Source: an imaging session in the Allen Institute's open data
# One picture, two sets of neurons: how running and gaze change which cells of visual cortex answer

A mouse with nothing to earn watched eight photographs for an hour. Seven times she broke into a run that lasted two to five minutes, and in between she sat still. Summed over the recorded cells of her visual cortex, running raised excitatory activity by only 23%. That modest figure hides an exchange: more than half of the picture-selective neurons were at least three times more responsive in one state than in the other. One set took over when she ran, another when she stopped. The first mostly needed locomotion. The second owed about half of its preference for rest to where the resting eye pointed.

## The circuit and the experiment

Primary visual cortex (V1) receives the retinal image through the thalamus and passes it to a ring of higher areas, among them the lateromedial (LM), anterolateral (AL) and anteromedial (AM) areas. Excitatory neurons in the upper layers carry much of this traffic. Whether one fires depends on what lies in its patch of the visual field, on local inhibition, and on signals reporting arousal and movement.

In this Allen Institute session, 646 excitatory neurons were imaged together with the calcium indicator GCaMP6f, about 11 times a second. They lay 175 and 275 µm deep in V1, LM and AL, and 275 µm deep in AM. The upper depth is in layer 2/3, and the lower is probably near its border with layer 4. Activity here means calcium events, which report bursts better than single spikes. The neuropil, the mesh of axons and dendrites between cell bodies, provides a local average.

The mouse, a female of nearly seven months, had been trained to lick when a picture changed. On this day the spout was withdrawn. Each picture appeared for 250 ms every 750 ms, typically twelve times before the next replaced it. There were 357 changes, and 179 flashes were omitted. It was her second session with this picture set. She ran for 40% of the hour, at a median 43 cm/s. All measurements below come from this one session; other work and guesses are marked as such.

## Running exchanges the active cells

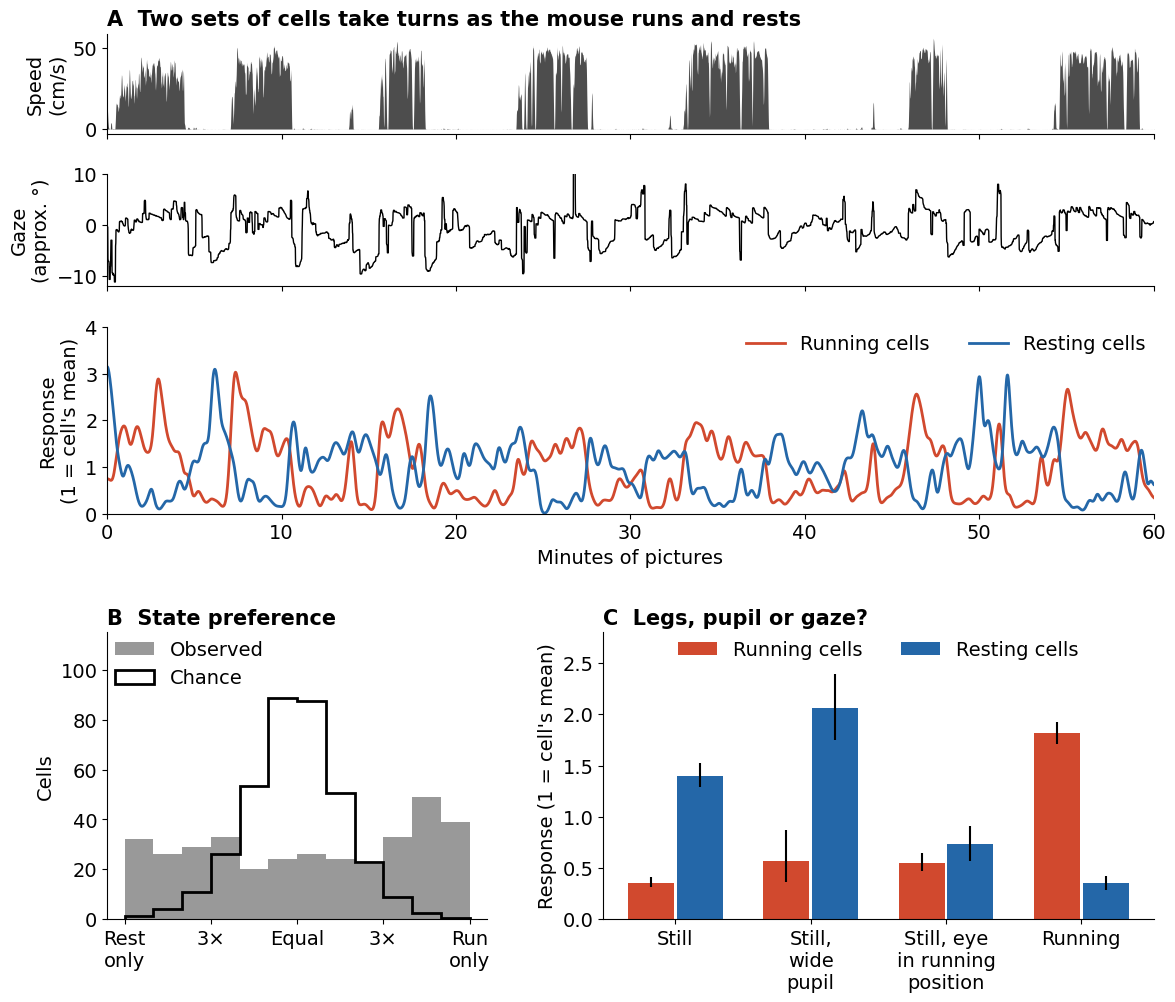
Of the 646 neurons, 357 distinguished among the pictures, and 292 of those singled out just one. Among the selective cells, 121 answered their best picture at least three times more strongly during running, and 87 at least three times more strongly at rest. Together these "running cells" and "resting cells" make up 58%, where a running record slid out of register gives 8%. For 81 cells the difference exceeded tenfold. They are the two ends of a broad continuum (panel B), found side by side in every area.

The exchange recurred with each bout (panel A). A strong preference in the first half hour had the same sign in the second in 94% of cells. State mattered more than elapsed time: the pattern of responses across cells and pictures correlated at 0.78–0.79 between the two half hours within a state, but at only 0.33–0.49 between states.

The picture remained readable throughout, though unequally. A readout fitted to the running cortex named the picture on 98% of fresh flashes during running and 62% at rest, against a chance level of 12.5%. One fitted at rest scored 85% at rest and 87% during running. The running cortex thus keeps enough of the resting code to be understood, and adds a more dependable code of its own.

A brain that shifts under the microscope could mimic this by carrying cells out of focus. That seems a minor factor. Baseline brightness differed between states by about 2% or less in nine cells out of ten, although those small differences did correlate with state preference (0.34). A cell's largest signal in its disfavoured state was typically about three quarters of its largest in the favoured one, so the cells stayed visible.

## One set mostly follows the legs, the other partly the eye

Three things changed when the mouse ran. Her legs moved, her pupil widened by 38%, and her eye settled roughly 5° to one side of its usual resting position. Moments when these came apart suggest which mattered (panel C above). Responses here are relative to each cell's own average, on flashes that played no part in classifying it.

Running cells gave 0.36 at rest and 1.82 during running. When she sat still with a pupil nearly as wide as in running, they reached only 0.57. When she sat still with her eye in the running position, they reached 0.55. Neither pupil-linked arousal nor gaze alone could stand in for locomotion. Yet the legs were not indispensable. On 27 flashes, mostly in two brief episodes, the still mouse had a wide pupil and an eye turned beyond the running position, and these cells averaged about 3. One episode shows at minute 51 in panel A.

Resting cells gave 1.40 at rest and 0.35 during running, which looks like suppression by arousal. Yet a wide pupil in the still mouse raised them to 2.06. What lowered them was the eye. With the mouse still and her gaze in the running position they fell to 0.74, about 60% of the way to their running level, or 40% if activity late in the gap between flashes is counted. Cells without a state preference barely changed, from 0.96 to 0.85. In 24 stretches where the eye moved while the mouse stayed still and the picture stayed the same, resting cells gave 1.62 at one eye position and 0.55 at the position nearer the running one. Such eye movements also roughly doubled the weak response of the running cells.

The probable mechanism is simple. A narrowly tuned cell needs a particular contour in its receptive field, and a few degrees of eye rotation can take that contour away. About half of what looks like inhibition by running may therefore be a changed retinal image, although an eye-position signal reaching cortex is not excluded. The running code needs something more: with the still mouse's eye in the running position, the running readout improved by only a few percentage points. Other work shows that locomotion amplifies visual responses in V1 (Niell and Stryker, 2010), partly through VIP interneurons, which inhibit other inhibitory cells (Fu and colleagues, 2014). Such a release could lift cells whose input otherwise stays just below threshold.

## The net gain is deep, and each bout starts with a surge

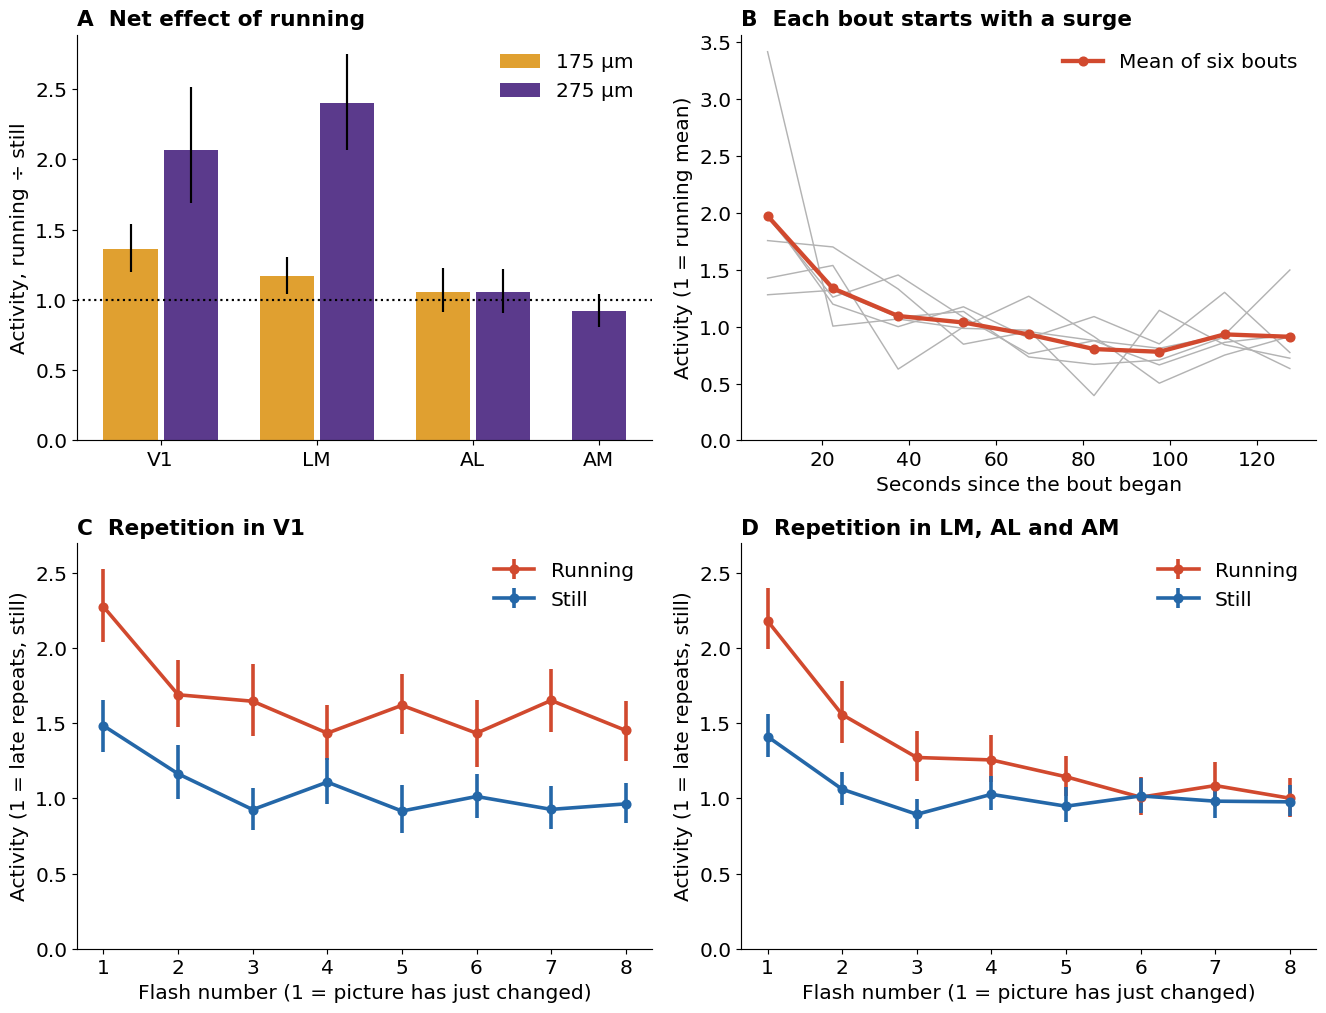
Gains and losses did not balance equally everywhere (panel A). At 275 µm, running multiplied activity by 2.1 in V1 and 2.4 in LM, although the V1 figure drops to 1.7 without one unusual cell described below. Just 100 µm higher, the factors were 1.4 and 1.2. AL and AM showed no clear net change, with factors of 0.9 to 1.1. This decline toward anterior areas agrees with a larger survey (Christensen and Pillow, 2022).

A flat total could hide a change in timing. In AL, running raised activity by 20% in the half second after picture onset and halved it late in the gap. Measured from the level just before each flash, the fluorescence response grew in all seven fields, 1.5 to 1.6 times in the neuropil and 1.4 to 1.9 times in cell bodies. Running thus made each flash stand out more, whether or not the total rose. The boost seemed to need a picture: during the one long run in front of a blank screen, activity fell to about 60% of its level in the preceding minute of rest.

The start of a run was special (panel B). Activity in the first 30 seconds was 1.9 times that one to two minutes later, and the excess appeared in all six bouts that began from a long rest. The mouse was actually slower at the start, 32 against 45 cm/s, but her pupil was 10% wider. Her eye also moved more often, yet the surge was still 1.8-fold when it held steady. A passing burst of a neuromodulator such as noradrenaline is a plausible guess.

This surge supplied most of the overall gain. After the first minute of a run, total activity was only 1.03 times its resting level. Deep V1 and LM stayed well above rest, while AL and AM sank to about 0.8, and the exchange of cells persisted.

The hour itself wore little away. The first two minutes of pictures, which included the start of a run, evoked 1.6 times the later activity. Even so, the last twenty minutes matched the first twenty, at 0.96 during running and 1.01 at rest.

## Running favours what has just changed

Repetition weakened responses within seconds. The first flash of a picture evoked 1.62 times the activity of late repeats (the fifth flash onward), the second 1.2 times, and the third hardly more than the late level. A change recruited more cells, 3.2% against 2.0%, while the response of an active cell stayed the same size. An omitted flash allowed partial recovery, making the next response 22% larger. Synaptic depression or a similar fatigue that recovers over seconds would produce this.

Running sharpened this adaptation most clearly in the higher areas (panels C and D above). There it scaled the first flash by 1.54 and late repeats by only 1.04. Their contrast between a changed and a repeated picture therefore rose from 1.4 at rest to 2.1 during running. This held in upper LM, both depths of AL, and AM. Deep LM was the exception, amplifying repeats at least as much as changes. In V1's summed activity, running scaled everything alike, the first flash by 1.52 and late repeats by 1.48. The difference between areas is only suggestive, because that sum leans on the busiest cells. With every cell counted equally, V1's contrast also rose, from 1.4 to 1.9.

The mouse noticed the changes, reward or not. When running, she slowed by 8.5 cm/s after a change, compared with 2.1 cm/s after a repeat. Braking did not create the cortical effect, since the contrast in the higher areas was still 2.1 when speed and gaze held steady. A guess is that the stronger drive during running depresses synapses more deeply, so that the extra signal gets through mainly while the picture is fresh.

## Upper cells brighten first, and rebound at rest

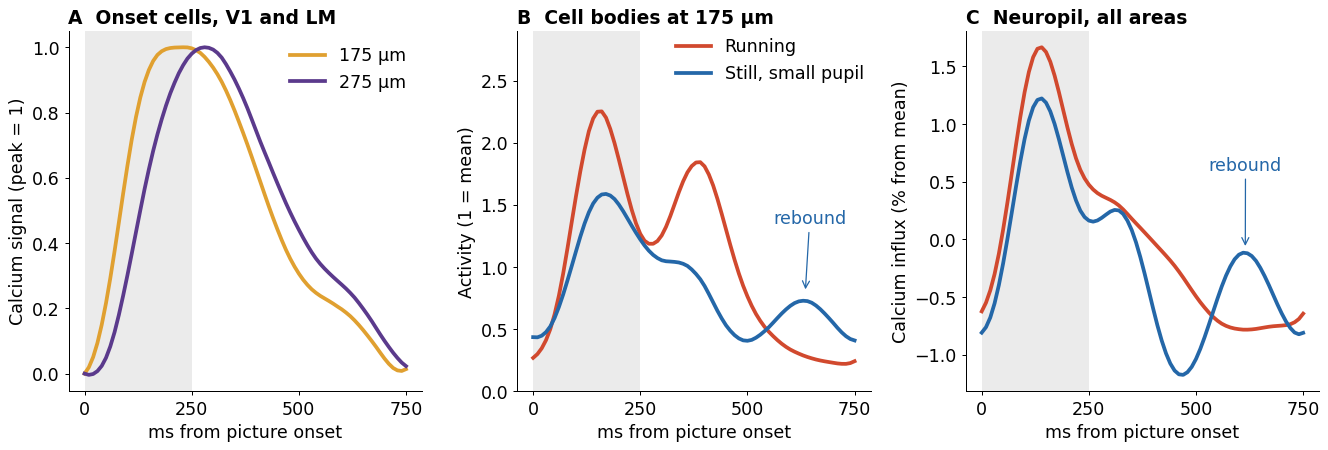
The textbook flow of excitation runs upward from layer 4, but here calcium rose first in the upper cells (panel A; shading marks the picture). Among V1 and LM cells that answered picture onset, the calcium signal reached half height at about 100 ms at 175 µm and 140 ms at 275 µm. Both depths of an area were scanned simultaneously, and the lag was independent of signal strength. It was about 20 ms in the neuropil and was not significant in AL. The deeper cells may need longer to build up a burst, but their calcium signals were also slightly slower in shape, so the order of first spikes remains unknown. Another group, 32% of selective cells, peaked only after the picture had gone, typically 430 ms after onset.

When the mouse sat with a small pupil, a further wave appeared while the screen was blank (panels B and C). The neuropil signal dipped at about 465 ms and rebounded at about 615 ms in all four areas. Activity in the upper cell bodies doubled from dip to rebound, whereas over the same interval during running it fell by more than half. The deeper cell bodies barely joined in, and five cells supplied nearly half of the rebound in cell bodies. The wave carried a trace of the picture, since cells rebounded more after the one they preferred. It did not occur after an omitted flash, which argues against anticipation of the next one.

The rebound came about 300 ms after the preceding peak. That suggests one cycle of the 3–5 Hz rhythm that visual stimuli can trigger in mouse V1 (Einstein and colleagues, 2017), plausibly a rebound from inhibition in the loop between thalamus and cortex. Other work ties a similar rhythm to familiar stimuli (Gao and colleagues, 2021). Here the wave depended on state and was no larger for the familiar pictures described next.

## Two old pictures recruit few cells

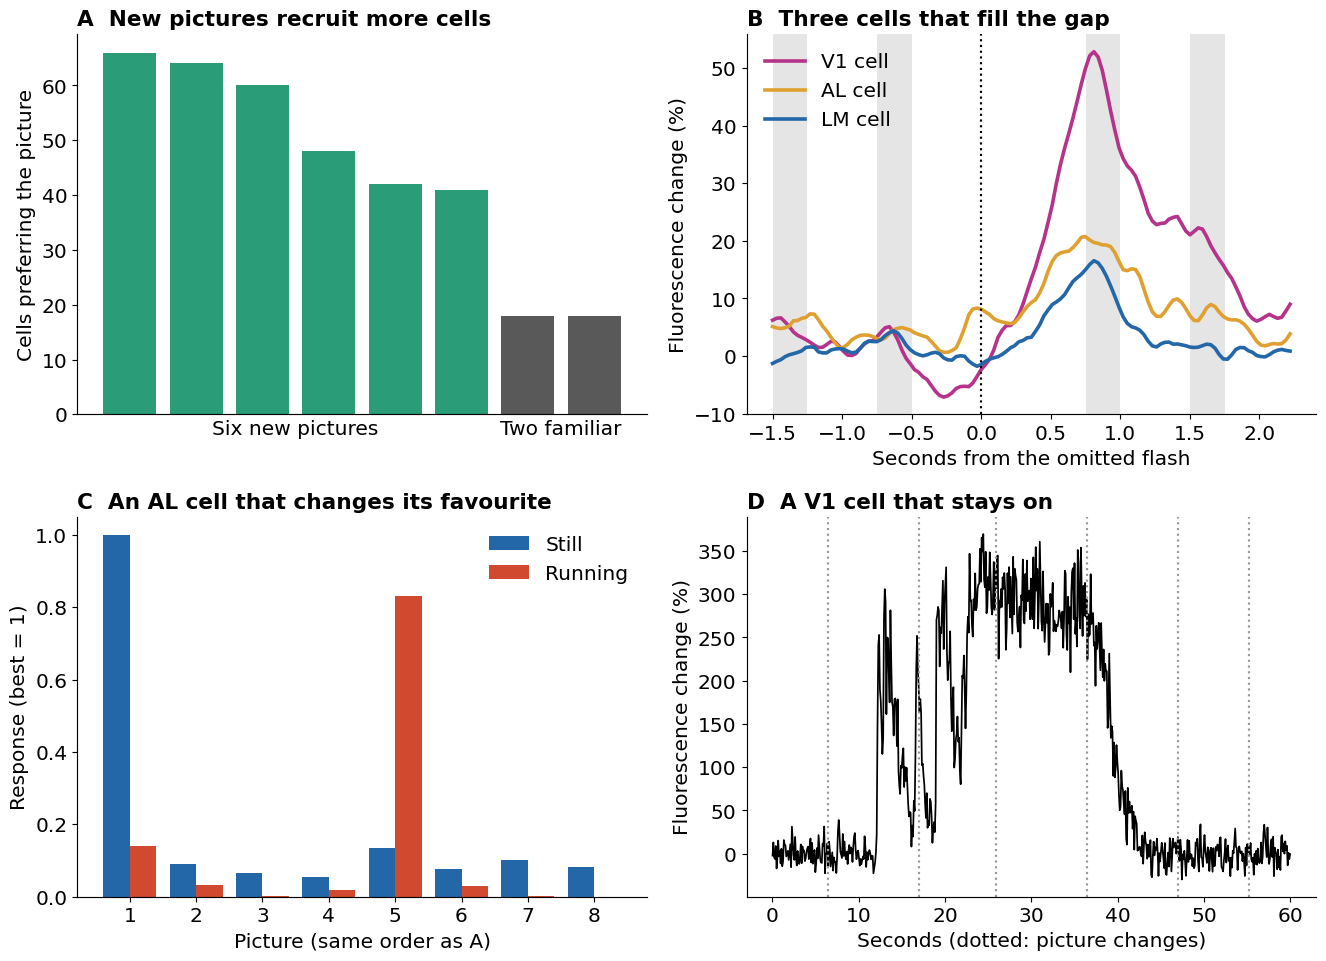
In the Allen design, two pictures in this set are carried over from training and six are new. The session's own records do not mark which, so that assignment is assumed here. The two familiar pictures were each the favourite of 18 cells, while each new picture was the favourite of 41 to 66 (panel A). Familiar pictures evoked 64% as much total activity, with a deficit during both running and rest. The few cells that preferred them responded as strongly as other cells did to their own favourites. The difference lay in how many cells took part.

Weaker responses to familiar pictures are known from this task (Garrett and colleagues, 2020), and learned inhibition is one proposed cause. This session suggests that the difference survives into a second exposure, without reward, when old and new are interleaved. But the two pictures may simply be weaker stimuli: any given pair would rank last by chance one time in 28. Upper V1 also showed no overall deficit, largely because two vigorous cells supplied 57% of its response to one familiar picture.

## A sparse code, and the cells that stand out

The median neuron produced 1.1 detectable events a minute. About 2% of cells were active on a given flash, and the busiest tenth supplied 49% of all activity. A typical selective cell answered only 8% of the flashes of its favourite picture, and just seven cells answered more than half. Event sizes were less extreme: a cell's largest was typically four times its median. Responses came in mild streaks. After one response, a cell's chance of another two flashes later averaged 16%, compared with 9% after a failure, as expected if slowly changing state and gaze help decide who can fire. Indifference to eight pictures said little about a cell, since a film shown afterwards reliably drove 28% of the unselective cells and 27% of the selective ones.

Omitting a flash roughly halved population activity, but nine cells became more active, seven of them in upper V1 and LM. The strongest, in V1, fired on 34% of omissions and 3% of ordinary flashes, whichever picture was missing. Its signal climbed until the next picture cut it off (panel B above). Such ramps are typical of VIP interneurons and rare in excitatory cells (Garrett and colleagues, 2020). They need not signal a violated prediction. These nine cells were typically 2.6 times more active during minutes of blank screen than during pictures, where the ordinary cell was about a third less active. Most are probably held down by each flash and escape when one is missed. During an omission they reached more than twice even their blank-screen rate, so a rebound or a timing signal may add to that release.

One deep AL cell changed its favourite with the state of the mouse (panel C). At rest it answered one picture about seven times more strongly than a second, and during running it preferred the second about sixfold. The reversal held in both half hours, and a change in overall gain cannot produce it. Gaze explains only one side of it. With the still mouse's eye near the running position, the response to the first picture more than halved, but the response to the second did not appear.

One deep V1 cell spent half of its whole hour's activity in a single episode of about 27 seconds, staying on through the blank gaps and across a picture change (panel D). The surrounding neuropil did not follow. A similar episode came 24 minutes later, and both fell during running, which is why this cell inflates the gain of deep V1. Persistent firing, or a calcium load that saturated the indicator, could explain it.

## What this cortex suggests

In this mouse, the cells that stood for a photograph were stable across an hour but could change within seconds when she stopped running or moved her eye. Locomotion added activity, most lastingly in deep V1 and LM, and tilted the cortex, most clearly its higher areas, toward reporting change. Gaze helped choose which cells had anything to report. These are correlations from one animal with one field at each site. They show nonetheless that an area whose average activity ignores running, as AL's did, can be using substantially different neurons in the two states.

